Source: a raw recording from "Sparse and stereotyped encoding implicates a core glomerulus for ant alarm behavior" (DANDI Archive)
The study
The authors image odour-evoked calcium signals in the antennal lobe, the brain's first smell centre, of living clonal raider ants (Ooceraea biroi). They ask how alarm pheromones are represented across its glomeruli and how alike this is between individuals.

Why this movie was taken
It is one of many recordings in which ants receive an alarm pheromone, a general odorant or paraffin oil (negative control); this one belongs to the general odorant set. A 60-day-old transgenic worker received 48% ethylpyrazine from 2.3 to 7.3 s. GCaMP6s in olfactory sensory neuron axons brightens as calcium rises. Right antennal lobe, two-photon; up is given as lateral and right as anterior, but the picture may be rotated or mirrored. Left panel: fluorescence, dim planes brightened. Right panel: largest rise over the first two volumes, black 0% or less to white +299%; falls are not shown, and movement or depth drift can cause speckle, patches or bright edges. Each frame is a maximum projection of 8 of 33 planes (35-140 µm deep, 15 µm apart), so depth is lost. Sideways shifts were cancelled; bleaching and depth drift were not corrected. 40 volumes, about 1.2 s apart, 0 to 47.18 s; 0.385 µm per pixel; no printed clock or scale bar.

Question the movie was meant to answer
Does fluorescence in the antennal lobe change around the ethylpyrazine stimulus, and if so where, when and for how long?

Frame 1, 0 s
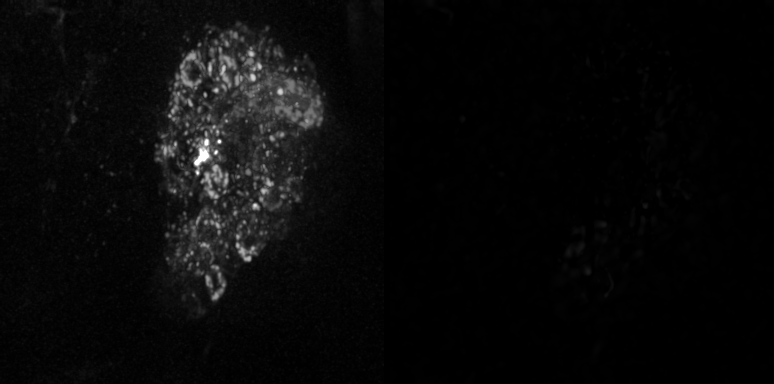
The antennal lobe is awaiting odour, with its sensory axons at resting calcium. Olfactory sensory neurons in the antenna detect odorants through membrane receptors and send axons into this lobe, where they end in glomeruli, balls of neuropil in which they synapse onto projection neurons and local interneurons. In insects generally, axons expressing the same receptor converge on the same glomerulus, so an odour's identity becomes a spatial pattern of active glomeruli; clonal raider ants have about 500 (PMC11265976). When spikes reach the terminals, calcium enters, triggers transmitter release and makes GCaMP6s brighten, so this signal reports input to the lobe rather than its output.

Resting GCaMP6s already outlines the lobe: several glomeruli appear as beaded rings with darker cores, consistent with axon terminals concentrated in the outer rind, as in other Hymenoptera. The intensely bright clump could be concentrated indicator, autofluorescent material or a glomerulus with high resting calcium, which a resting volume cannot tell apart. The change map is nearly empty, with only faint specks and patches, most visible toward the nominally medial end. This is expected because this volume helps define the baseline, so it cannot rule out steady spontaneous firing. Ethylpyrazine, arriving at 2.3 s, will test which glomeruli its receptors drive, and for how long.

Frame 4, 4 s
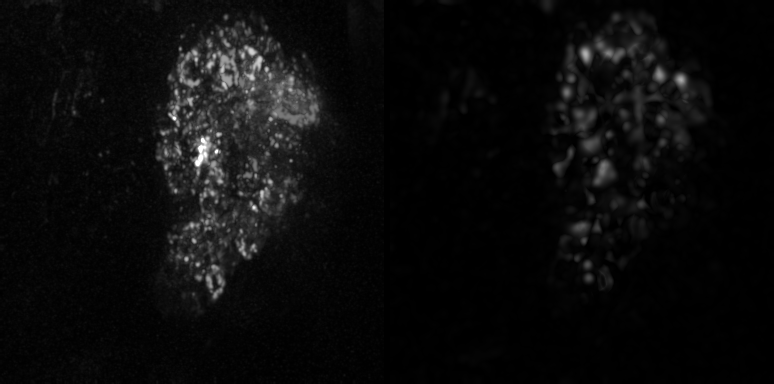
The lobe changes just as ethylpyrazine arrives, but much of that change is probably the brain moving rather than sensory axons taking up calcium. The change map was almost empty until about 1 s. Patches appear across the lobe at about 2 s and strengthen by 4 s, the brightest near its nominally lateral and anterior margins.

Resting anatomy changes too. The beaded glomerulus beside the bright clump loses its pattern, the clump breaks into a different shape, and the thin strands outside the lobe look different and give faint patches of their own. Odour input would brighten a glomerulus's axon rind without rearranging it, so tissue has probably shifted in depth. The ant may have moved when the air stream switched or by chance: in this ant's paraffin oil trial, similar scattered patches appear at the same moment, so odour is not needed to explain them.

Some compact patches could still be glomeruli driven by ethylpyrazine. A true response should hold its place while resting anatomy comes and goes, whereas movement patches should follow the anatomy. The laboratory's published analysis treats the first five volumes, about 6 s, as baseline because responses had typically not begun (PMC11265976), so input at 4 s would be early.

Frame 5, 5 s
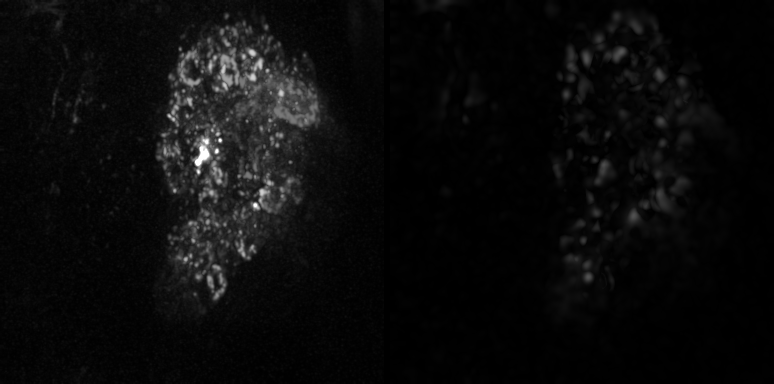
Part of the lobe's apparent calcium rise fades within one volume, although ethylpyrazine is nominally still arriving. The rise across most of the lobe weakens by about a third, and by about half in the lateral lobe, while the bright clump pulls back into a compact body and the strands outside the lobe sharpen. Resting structures changing along with the patches fits tissue moving partway back in depth, which strengthens the movement reading.

Early fading alone would not exclude odour input: receptor adaptation or inhibition of axon terminals by local interneurons can cut calcium before an odour ends.

A few patches hold their place, notably a wedge just medial to the clump, now about half as strong. New ones appear in the anterior-medial lobe, where a rounded glomerulus stands out more clearly with a crescent-shaped rise at its margin, averaging about 33% over the glomerulus against 8% one volume earlier. Its sensory axons may be responding, but a crescent is also what a shifted edge produces, so persistence in the next volumes matters.

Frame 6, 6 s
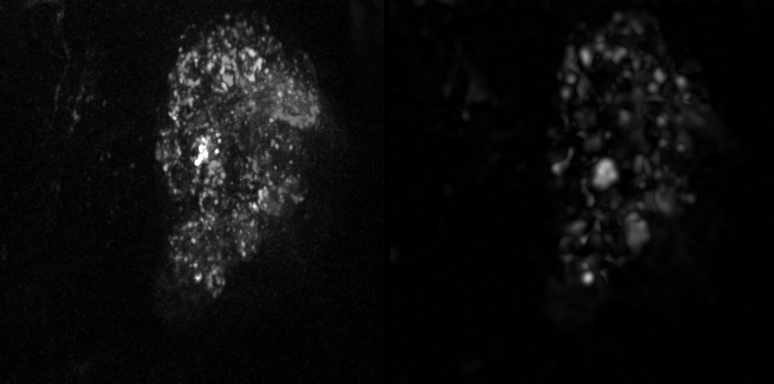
The strongest rise, about 4 s into the odour, lies in one glomerulus just medial to the bright clump, but it is probably displaced tissue rather than ethylpyrazine input. The wedge noted earlier has filled out into a compact, rounded patch averaging about 150%, a shape that calcium entry into many converging axons would also give. Yet the axon terminals there lost their resting pattern when the lobe first shifted and are still slightly dimmer than before the odour. The rise therefore more likely comes from a glomerulus entering a sampled plane that was dark at baseline. A second, weaker rounded rise appears just as suddenly farther medial, along the anterior margin.

The anterior-medial glomerulus behaves differently: its crescent spreads into a diffuse patch and strengthens modestly, to about 46%, so its sensory axons may be starting to take up calcium. In this preparation responses typically begin only after about 6 s (PMC11265976).

Movement has not ended, however. The clump breaks up again, the lateral and medial glomerular rings lose definition, and small spots strengthen across the lobe, including at its medial end, so the anterior-medial rise is not yet secure either.

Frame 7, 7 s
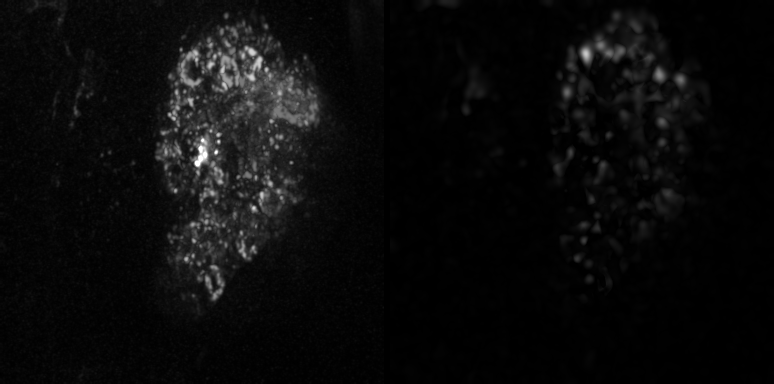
Displacement, not sensory input, is now the likelier source of the rounded rise beside the bright clump, which loses over four-fifths of its signal within one volume just as the odour is nominally ending. It shrinks to a faint, elongated remnant, and the rounded rise farther medial almost vanishes. Calcium can leave axon terminals quickly once firing stops, but GCaMP6s usually fades over a second or more, so so complete a loss is fast for odour offset alone.

The anatomy changes with it: glomerular rings at the lateral and medial ends regain their definition, and beaded terminals beside the clump rearrange. Tissue moving back in depth is therefore the likelier main cause, since a whole glomerulus can move into and out of a sampled plane.

A brief true response on top of movement remains possible. The anterior-medial glomerulus dims too but keeps a weak, rounded rise in the place where it first appeared at 5 s, and small lateral spots also persist. These either carry continuing sensory input or mark a leftover shift.

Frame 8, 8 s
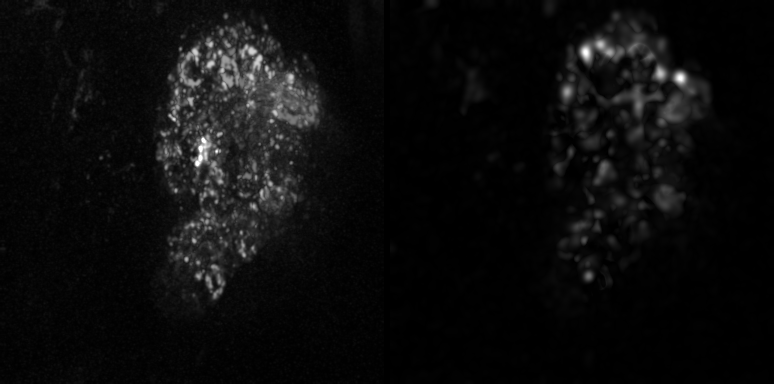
Two rounded glomeruli in the anterior lobe gain signal about a second after ethylpyrazine nominally ends, and this rise is harder to blame on movement than the one at 6 s. The anterior-medial one strengthens in the place it held at 7 s, from about 28% to 51%, and a larger one near the anterior-lateral margin fills out from about 25% to 67% as its axon terminals brighten. The lateral and medial glomerular rings meanwhile keep their shape. Calcium entering many axons of one receptor type could do this. The lateness is not by itself suspicious, since responses in this preparation typically begin only after about 6 s (PMC11265976), perhaps because odour takes time to travel through the delivery line.

Movement still contributes, though. The bright clump changes shape slightly, a ring appears in the central lobe, and small lateral spots strengthen too. A branched, cross-like rise follows what look like dim gaps between glomeruli, where few terminals are expected; stray light or a small depth shift would look large against such a low baseline.

The site medial to the clump partly refills at the same moment, as expected if it follows the tissue's depth.

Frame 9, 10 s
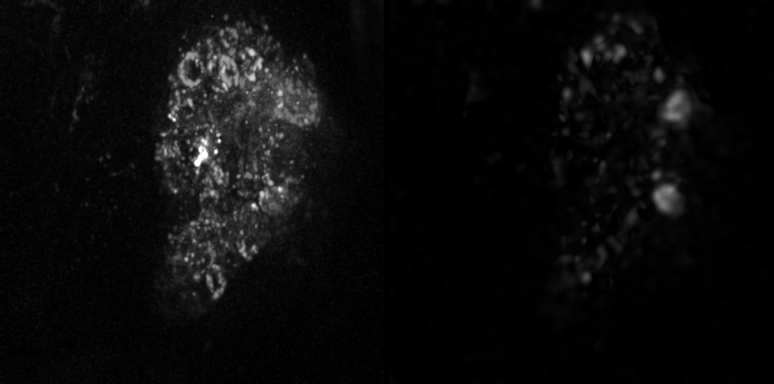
Two anterior glomeruli are now probably receiving real sensory input, because their calcium signal climbs while the movement-like signal falls away. The anterior-lateral and anterior-medial rises strengthen where they stood at 8 s, each to more than 90%, and become compact, each filling much of a rounded glomerulus. Over the same interval the lateral spots dim, the cross-like rise between glomeruli disappears, and glomerular rings and the bright clump sharpen. Tissue returning toward its starting depth should weaken false rises, so two selective gains are best explained by calcium entering converging axons, probably of two receptor types.

Ethylpyrazine nominally ended more than 2 s ago, but the timing fits this preparation, where peak responses are measured in volumes 9 to 14, about 10 to 16 s (PMC11265976). Delivery lag or lingering odour could account for that delay; an offset response is possible, and movement may have masked an earlier onset. A leftover depth shift confined to these sites is not excluded by this volume alone.

The site medial to the clump fades again as the anatomy settles, in keeping with displacement there.

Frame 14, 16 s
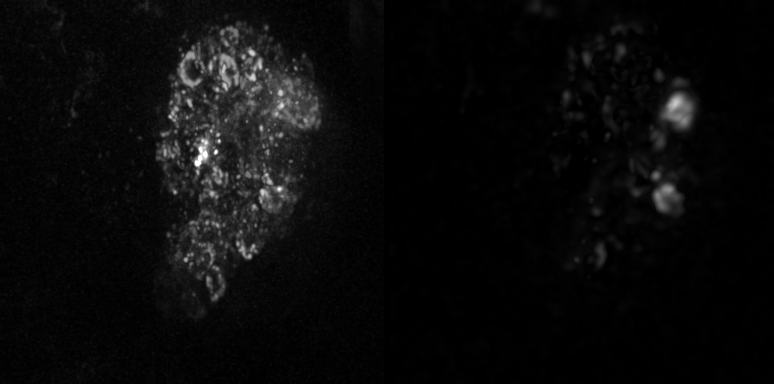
The anterior-lateral glomerulus keeps gaining calcium for almost 9 s after ethylpyrazine nominally ends, while the anterior-medial one holds roughly level. The anterior-lateral rise grows from about 95% at 11 s to about 135% by 16 s; the anterior-medial one stays between about 80% and 100%. GCaMP6s that had lost its calcium should have dimmed clearly by now. Slow clearance from terminals could hold a level, but a continuing climb needs calcium entry to exceed removal, so anterior-lateral axons are probably still firing. Lingering odour or slow unbinding from receptors could sustain them.

Smaller rises elsewhere come and go, and the bright clump loosens slightly by 16 s, yet both glomeruli keep their places. That steadiness separates them from fluctuating movement. The crescent near the medial glomerular ring appears by 11 s and weakens by 16 s, as a shifted edge might.

Persistence is not proof, however: a lasting or growing local depth shift would also produce a sustained rise. A gradual fall in both glomeruli while the anatomy stays still would favour sensory input.

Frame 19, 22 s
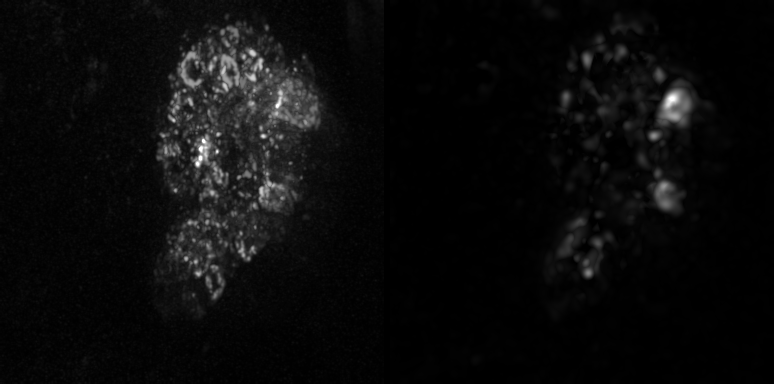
The two anterior glomeruli stay high in calcium almost 15 s after ethylpyrazine nominally ends, but they no longer behave alike. The anterior-lateral one holds between about 130% and 145%. The anterior-medial one peaks at about 127% at 17 s, then falls by some 40% by 21 s, when the bright clump and glomerular rings have changed little. That may be the start of recovery. If two receptor types are involved, their axons could differ in how long they keep firing or how quickly their terminals clear calcium, but a local depth drift too small to disturb the landmarks could also do it.

At 22 s the lobe probably moves again: the clump breaks up, the strands outside blur, and scattered rises appear across the lobe, strongest near the medial end. Late calcium entry there is unlikely, since resting anatomy changes at the same moment. Both anterior rises survive this disturbance with only modest changes in shape, which weakens the idea that a fixed depth shift created them. The anterior-medial signal at 22 s, little changed, cannot be separated from the movement.

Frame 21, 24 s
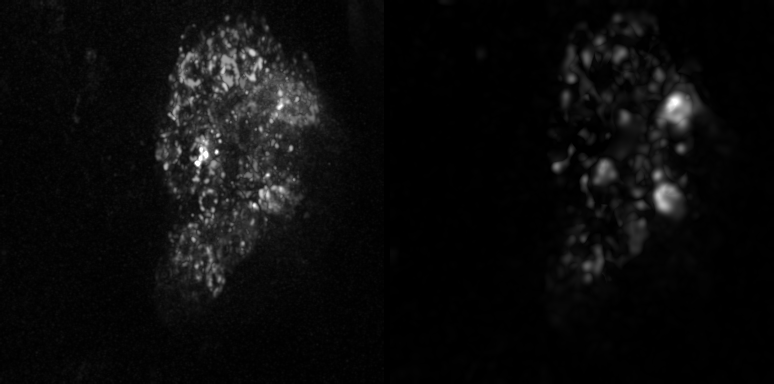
The lobe is still moving, and the anterior-medial glomerulus regains calcium signal by 23 s and holds it at 24 s, about 17 s after ethylpyrazine nominally ends. My 22 s suggestion that its dimming began recovery now looks wrong: a small depth shift probably lowered its signal, although a fresh burst of sensory firing is possible. The anterior-lateral glomerulus climbs to about 170%, its highest yet. Its terminals may still be gaining calcium, but movement could add to the increase.

Movement is the likelier cause of the scattered rises that strengthen across the lobe by 24 s. The medial and lateral glomerular rings lose definition, a different ring appears in the central lobe, and the strands outside sharpen. The site medial to the bright clump refills as a rounded patch just as the anatomy changes, repeating its behaviour at 6 s. That recurrence long after the odour strengthens the view that a glomerulus there moves in and out of the sampled planes, though spontaneous firing is not excluded.

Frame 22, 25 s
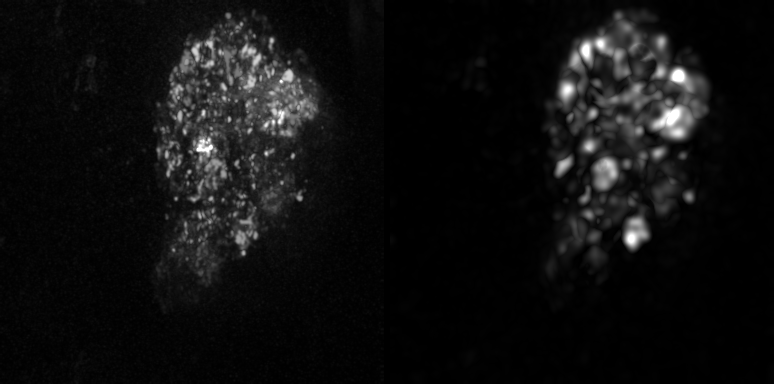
The lobe probably makes its largest movement so far, so calcium can hardly be read at this moment. The glomerular rings disappear almost everywhere, axon terminals form a different beaded pattern, the bright clump breaks up and the medial end dims. Strong rises appear across the lobe along with these changes. A late burst of firing in so many receptor types is unlikely about 18 s after ethylpyrazine nominally ended, and would not rearrange resting anatomy.

The anterior-medial glomerulus falls from a strong rise to a faint patch within one volume, too abruptly for GCaMP6s decay alone. It has probably left the sampled planes. A bright beaded cluster farther medial, where a rounded rise also appeared at 6 s, is more likely another glomerulus brought into view than this one displaced, since at 6 s and faintly at 24 s both sites were visible together. The anterior-lateral rise breaks into streaks and a separate bright spot, while the site medial to the clump fills out again, as expected if it tracks depth.

Surviving the smaller movement at 22 s was therefore weaker evidence than I suggested. If both anterior rises return with the original anatomy, they may still reflect sustained sensory input.

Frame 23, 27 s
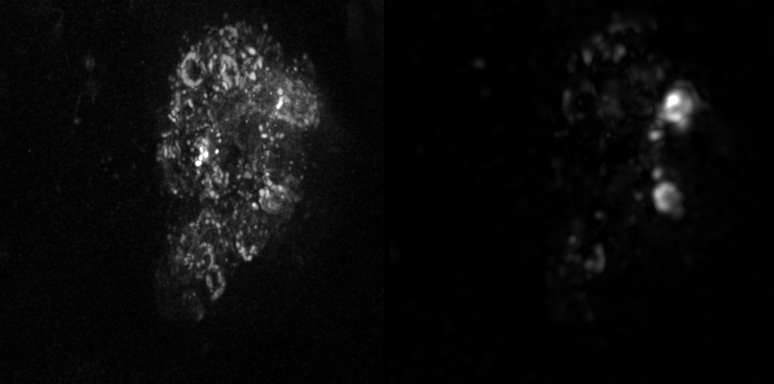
The lobe settles back near its resting anatomy, and the same two anterior glomeruli are still high in calcium almost 20 s after ethylpyrazine nominally ended. Nearly all the scattered rises vanish as the lateral and medial glomerular rings reappear, so the 25 s burst was mostly movement. The anterior-lateral and anterior-medial glomeruli instead return as compact rises, which passes the test I set at 25 s: their signal belongs to those glomeruli and was only hidden when the tissue shifted.

The anterior-lateral rise averages about 180%, nearly twice its level at 10 s in a similarly settled volume. Continued sensory firing, perhaps because odour lingers at the antenna, explains such slow growth better than slow calcium clearance alone, which could only delay a fall; the anterior-medial one, at about 110%, could reflect either. A small local depth offset could still contribute, and this recording alone cannot prove that the odour caused the rise.

The site medial to the bright clump goes dark again, as expected if it tracks depth. A weak crescent near the medial ring and small spots posterior to the two glomeruli remain uncertain.

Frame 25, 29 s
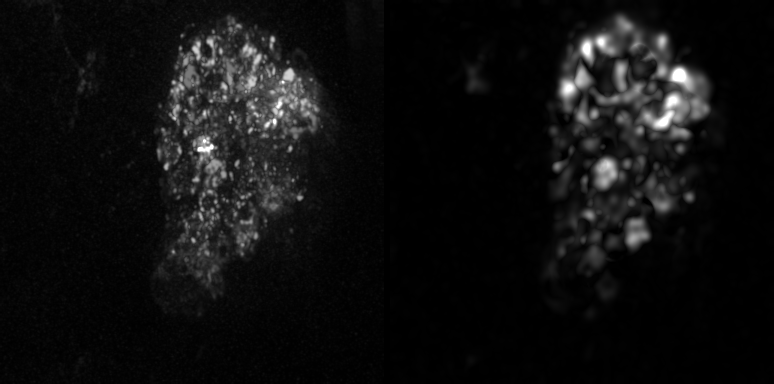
The lobe holds still for one more volume and then moves again, much as it did at 25 s. At 28 s both anterior glomeruli remain high in calcium, more than 20 s after ethylpyrazine nominally ended, with the lateral and medial rings intact and only small spots and streaks appearing, mostly posteriorly.

By 29 s those rings are lost, the bright clump flattens, and strong rises fill the lateral lobe. The details closely resemble 25 s: the anterior-medial glomerulus loses about 40% of its rise and becomes diffuse, a compact rise returns farther medial, the anterior-lateral rise breaks into streaks plus a separate bright spot, and the site medial to the clump refills. So close a repeat suggests the brain is pushed reversibly to a similar depth, probably by muscle contraction or haemolymph pressure, rather than many receptor types firing together. Sensory calcium cannot be judged at this moment, so this says nothing about whether the anterior responses have ended.

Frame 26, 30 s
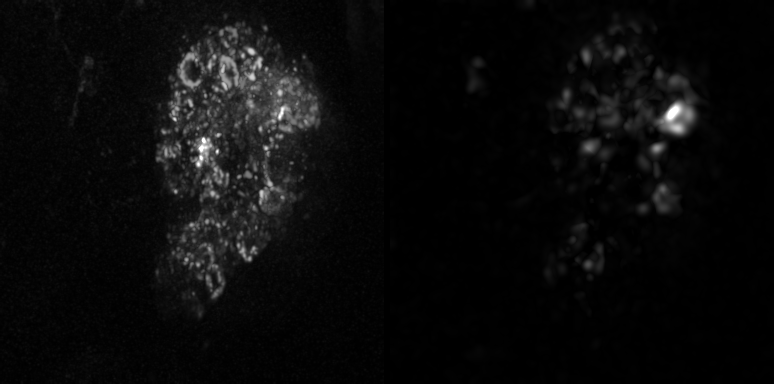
The lobe springs back to near its resting anatomy within one volume, and the anterior-lateral glomerulus is still high in calcium about 23 s after ethylpyrazine nominally ended. The lateral and medial glomerular rings reappear as nearly all the scattered rises collapse, and the site medial to the bright clump goes dark, so the 29 s burst was again mostly movement. The anterior-lateral rise regains a rounded outline, although an intense streak inside it, matched by bright axon terminals, may be a small leftover shift.

The anterior-medial glomerulus now behaves differently. It is clearly outlined again, yet its rise is only about 45%, weaker even than during the movement and well under half its level at 28 s. Its sensory axons may be firing less or their terminals finally clearing calcium, while the anterior-lateral input persists. Because my 22 s reading of recovery failed, and faint rises elsewhere suggest incomplete settling, this weakening counts only if it lasts through still volumes.

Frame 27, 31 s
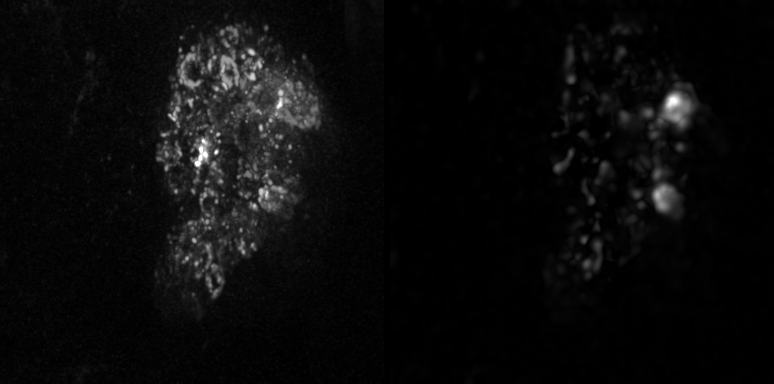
Both anterior glomeruli are high in calcium again about 24 s after ethylpyrazine nominally ended, so my 30 s suggestion that anterior-medial input was weakening now looks wrong. The anterior-medial glomerulus regains a strong rise that fills its rounded outline within one volume, and its view changes from a thin outline to a dense cluster of bright axon terminals. That change of texture suggests the tissue was still settling in depth at 30 s, so that less of the active terminals was sampled. Renewed sensory firing could also raise GCaMP6s this quickly, but needs an extra cause so late.

The anterior-lateral glomerulus stays high while its intense streak softens into a rounder peak, as expected if the streak was a leftover shift. The lateral rings hold and the bright clump tightens, but new thin, elongated rises along the posterior lobe suggest a small displacement remains. Sustained input to both glomeruli is therefore still the better reading, with no convincing recovery yet in either.

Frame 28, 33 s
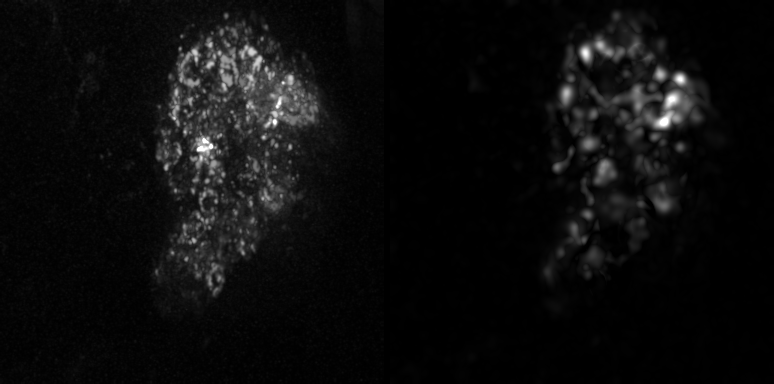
The lobe shifts again, about 25 s after ethylpyrazine nominally ended, and hides both anterior responses. The bright clump collapses into a short bar, the lateral rings break into beads and scattered rises spread along the lateral and posterior lobe. The medial ring survives, so this shift is probably smaller than those at 25 and 29 s.

The anterior-medial glomerulus falls to a weak, uneven patch as its dense cluster of axon terminals becomes sparse. The anterior-lateral one splits into intense spots around a dimmer centre. Such fragmentation fits different terminals entering the sampled planes better than fading or renewed sensory input. The site medial to the clump refills, as it does with each shift.

The cross-like rise between glomeruli also returns, much as at 8 s. Its recurrence without a new odour pulse supports displacement as its cause, and makes 8 s a less secure onset for the anterior responses than the more settled 10 s volume. Whether those inputs persist cannot be judged now.

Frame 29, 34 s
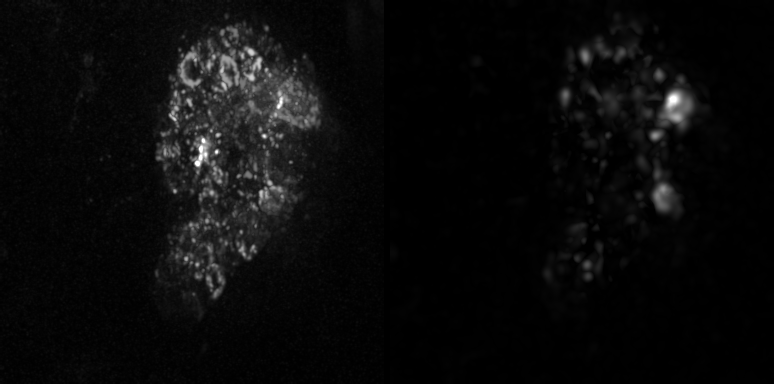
The lobe settles again, and both anterior glomeruli are still high in calcium almost 27 s after ethylpyrazine nominally ended. As the lateral rings re-form, the scattered rises fade, the cross-like one nearly disappears and the site medial to the bright clump goes dark. The anterior-lateral glomerulus instead gathers its fragments into one rounded rise, and the anterior-medial one refills its outline as its axon terminals become dense again. This third recovery after a shift makes it likely that the 33 s weakening was displacement, not the end of sensory input.

Such slow recovery far outlasts GCaMP6s decay. The concentrated odour (48%) may have lingered in the air or on the antenna and kept receptors active, though slow calcium clearance remains possible. Settling is incomplete: several lateral spots persist, and the anterior-lateral peak overlies a bright streak of terminals, so its strength is less certain than its presence. A repeatable local depth offset since baseline is still not excluded.

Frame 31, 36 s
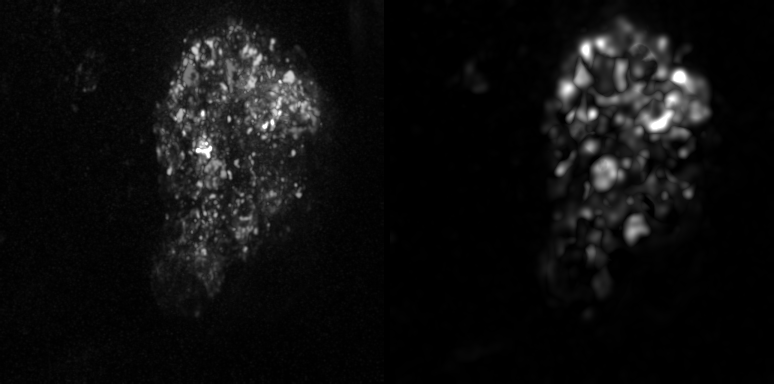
The lobe begins another shift at 35 s that becomes widespread by 36 s, again hiding both anterior responses. At 35 s, nearly 28 s after ethylpyrazine nominally ended, the anterior-lateral glomerulus still holds a strong calcium signal, about 120%, and the anterior-medial one about 60%, half its level at 28 s. The lateral rings remain recognisable, although the site medial to the bright clump has already refilled. The brain may have deformed unevenly, or moved partway through the volume, so that only some planes were affected.

By 36 s the glomerular rings disappear, the anterior-lateral rise breaks into spots and a bright crescent, and the anterior-medial rise falls to scattered remnants. This resembles 25 and 29 s, so displacement remains likelier than new firing across many receptor types.

The compact rise farther medial appears faintly at 35 s while the anterior-medial glomerulus is still in place, as at 6 and 24 s. That again favours a different glomerulus entering the sampled planes, though movement within a volume could image one twice.

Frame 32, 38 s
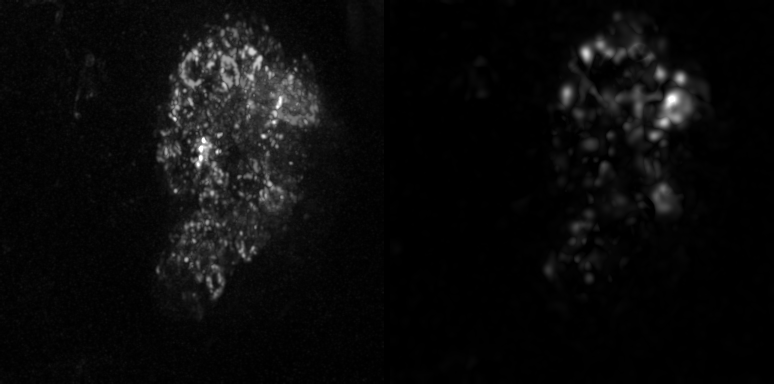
The lobe springs most of the way back, and the anterior-lateral glomerulus is still high in calcium about 30 s after ethylpyrazine nominally ended. The lateral and medial glomerular rings re-form as most scattered rises fade, while the site medial to the bright clump and the compact rise farther medial go nearly dark, so the 36 s burst was again mostly displacement. The anterior-lateral rise regains its rounded outline, although its peak overlies a bright streak of axon terminals and may be exaggerated.

The anterior-medial glomerulus returns at its old place but only weakly, with its terminals showing as an outline rather than a dense cluster. It looked much the same at 30 s and recovered one volume later, so incomplete settling is likelier than fading input. The returning cross-like rise between glomeruli and the persistent lateral spots also point to a leftover shift. Sustained input to the anterior-lateral glomerulus therefore remains plausible, while the anterior-medial one cannot yet be judged.

